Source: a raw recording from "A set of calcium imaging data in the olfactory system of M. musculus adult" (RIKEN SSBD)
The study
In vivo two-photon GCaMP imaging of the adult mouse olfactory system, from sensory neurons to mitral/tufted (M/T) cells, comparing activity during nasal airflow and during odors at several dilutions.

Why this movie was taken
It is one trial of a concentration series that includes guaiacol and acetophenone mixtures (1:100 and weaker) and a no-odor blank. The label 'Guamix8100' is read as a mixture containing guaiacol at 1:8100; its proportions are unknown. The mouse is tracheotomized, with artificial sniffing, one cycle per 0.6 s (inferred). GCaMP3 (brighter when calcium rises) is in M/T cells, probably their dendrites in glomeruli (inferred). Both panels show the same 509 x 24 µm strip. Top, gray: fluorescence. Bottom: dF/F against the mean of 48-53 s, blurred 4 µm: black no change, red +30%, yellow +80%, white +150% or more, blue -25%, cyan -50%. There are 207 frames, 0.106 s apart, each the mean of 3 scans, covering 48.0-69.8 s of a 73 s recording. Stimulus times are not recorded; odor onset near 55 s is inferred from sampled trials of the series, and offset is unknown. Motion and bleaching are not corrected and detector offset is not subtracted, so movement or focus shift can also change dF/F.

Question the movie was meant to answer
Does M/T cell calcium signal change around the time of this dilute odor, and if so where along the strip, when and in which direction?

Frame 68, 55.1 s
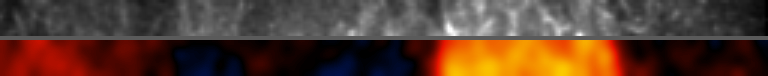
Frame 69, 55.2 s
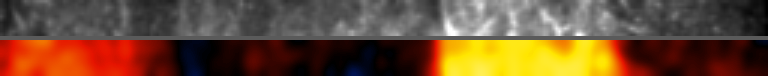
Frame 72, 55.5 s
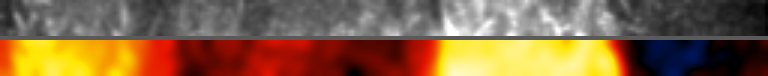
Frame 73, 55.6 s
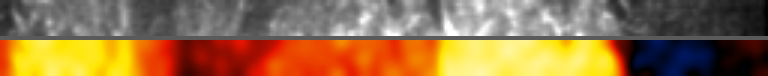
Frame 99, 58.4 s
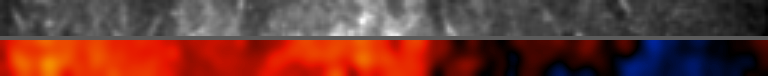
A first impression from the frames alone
Odor flips the mid-strip sniff phase by about half a cycle, so two glomerulus-sized territories go from alternating to pulsing together, then revert. Seen: before odor the mid-strip M/T signal peaks about half a sniff away from the first responder (48.7, 49.4, 50.0, 50.6 s against 48.6, 49.2, 49.7, 50.3 s). During odor its troughs coincide with those of the first responder, which keeps nearly its old timing. The faint pulse that returns after odor is opposed again. Inference: if a glomerulus had one fixed preferred sniff phase, odor would only scale its pulse. A phase jump on the first odor sniffs suggests that airflow and odor reach these M/T cells by routes with different delays, for example inhibition-shaped or exhalation-phase airflow drive replaced by direct odor-evoked excitation. The earlier notes mention the flip, but it is the least expected feature of the movie.

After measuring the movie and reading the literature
Odor shifts when a glomerulus pulses each sniff
A patch of mouse olfactory bulb that pulses at one moment of each sniff in plain air pulsed almost half a sniff away in all four odor trials examined and not in the one blank trial; the shift is real, but odor-driven shifts of sniff timing are already known and appear to be the subject of the study that made the movie.

What could not be tested comes first. The mechanism needs an airflow trace, a varied sniff period, sensory-axon or glutamate signals and cell-type identity; none exists in these files. All counts come from one mouse and one strip, with one trial per condition.

In plain air, two adjoining glomerulus-sized territories of mitral/tufted dendrites pulse once per artificial sniff, about half a cycle apart (171 degrees). When the dilute guaiacol mixture arrives, the middle territory's pulse doubles and its timing moves by about 160 degrees within roughly two sniffs. All 50 of 50 sub-blocks of that territory shift; none of 50 does in the blank. The same territory flips in 4 of 4 odor trials and in 0 of 1 blank. The blank was not perfectly stimulus-free, since its left territory also brightened.

The rest of the first reader's description holds less widely. The two territories come together in 2 of 4 odor trials: at Guamix100 the first responder's pulse collapses, and with the acetophenone mixture it flips too. The middle territory clearly reverts in 1 of 4, comes near its old timing at low amplitude in two, and does not revert after Guamix100. The first responder also drifts by up to 43 degrees in this movie.

Ordinary causes do not explain the flip. Lateral image motion is negligible. Averaging three scans moves a simulated phase by at most 1.2 degrees, and a broad range of slow, saturating indicator models by at most 26. That could matter for the small shifts of other territories, not for the large one. A shifted sniff clock would move all tissue alike, yet outer tissue moves the opposite way in all four odor trials. Axial motion cannot be measured.

The preferred explanation, inferred and not shown, is that direct odor excitation arrives at a different sniff time from the weak airflow-driven pulse and overrides it. Release from inhibition within one route, or recruitment of a second set of dendrites, remains possible. The reader's mechanism is therefore only partly supported.

It is probably not new. The likely source, Iwata, Kiyonari and Imai 2017, "Mechanosensory-based phase coding of odor identity in the olfactory bulb", could not be opened; its claim is taken from its title, from a citing paper and from memory. The nearest paper opened, PMC7378796, reports odor-evoked phase advance in putative mitral cells, smaller and in single cells. What may be left is the odor phase persisting after Guamix100, seen once, for which lingering odor is the simplest reading.

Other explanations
1. Two sets of dendrites in one territory (mitral and tufted, or out-of-focus haze), odor recruiting the second: about 25%, not excluded. The uniform phase over 50 of 50 sub-blocks does not separate it.
2. Excitation overcoming inhibition in one route (mitral-type phase advance, PMC7378796): overlaps with the preferred reading. Near 180 deg, direction is ambiguous (about 0.27 s earlier or 0.33 s later); the mean advance there is only about 62 ms.
3. GCaMP3 kinetics on a large signal: about 2%. A first small simulation gave at most 4 deg; a wider one (216 cases, burst broadening and saturation included) gave up to 26 deg, still far below 160. So kinetics could account for some of the smaller shifts (first, outer) but not the mid flip.
4. Sniff-timer shift or drift: about 1% as sole cause; blank steady, territories differ in sign.
5. Motion or focus: about 2%. Lateral motion negligible; axial motion cannot be measured here, but the pulse vanishes after odor while neighbours keep pulsing.
6. Processing of the raw data: averaging 3 scans moves a simulated phase by at most 1.2 deg; about 5.6 frames per cycle, so the sniff rhythm itself is not aliased. ROI averaging did not create it (50 of 50 sub-blocks). The dF/F display was not used. Only 48-69.8 s is available, which limits the reversion claim. Detector offset scales amplitudes, not phase.

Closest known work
NEAREST OPENED: PMC7378796, Ackels et al. 2020. Same: odor moves sniff timing of putative mitral cells (268.6 to 206.7 ms), not of tufted cells, attributed to baseline inhibition being overcome. Differs: electrophysiology of single cells, smaller mean shift, no neighbouring territories. Left as new against it: a near half-cycle shift seen over a whole glomerulus-sized territory, which the likely source paper probably already covers.
LIKELY SOURCE, NOT OPENED: Iwata et al. 2017 (no PMC id found); same subject, known here only through citations, title and memory.
PMC6597857, Short & Wachowiak 2019 (opened): says mitral-tufted timing differences in air disappear during odor, citing Fukunaga 2012, 2014; it could not compare clean-air latencies itself.
PMC12506969 (opened): cites Iwata 2017; its own subject is airflow discrimination.
PMC8691435 (opened): cites Iwata 2017 on mechanosensation helping the temporal odor code; honey bee.
PMC8059884 (opened): cites Iwata 2017 on sensory-neuron latencies; glutamate imaging.
PMC3027679, PMC3610170, PMC4672005 (opened): flow rate, respiration-linked or concentration-latency effects; no such flip in the passages read.

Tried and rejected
Period 0.605 s gave a false slow phase drift even in the blank; replaced by 0.598 s, then by a period fitted per trial outside the odor (0.5975-0.5985 s). First motion script failed, rerun in a check. First kinetics simulation (4 deg) was too narrow and is superseded by the wider one (up to 26 deg). First-responder phase late in Guamix100 and Acpmix100 not used (amplitude 0.01-0.04). Left territory not used as reference: weak baseline pulse, and it responds in the blank. High-passed mid-first correlation before odor is weak in Acpmix100 (-0.23) and Guamix900 (-0.49) although the sine fit gives 136 and 159 deg: antiphase is less exact there. PMC12236928 and PMC10904487 do not mention the likely source.

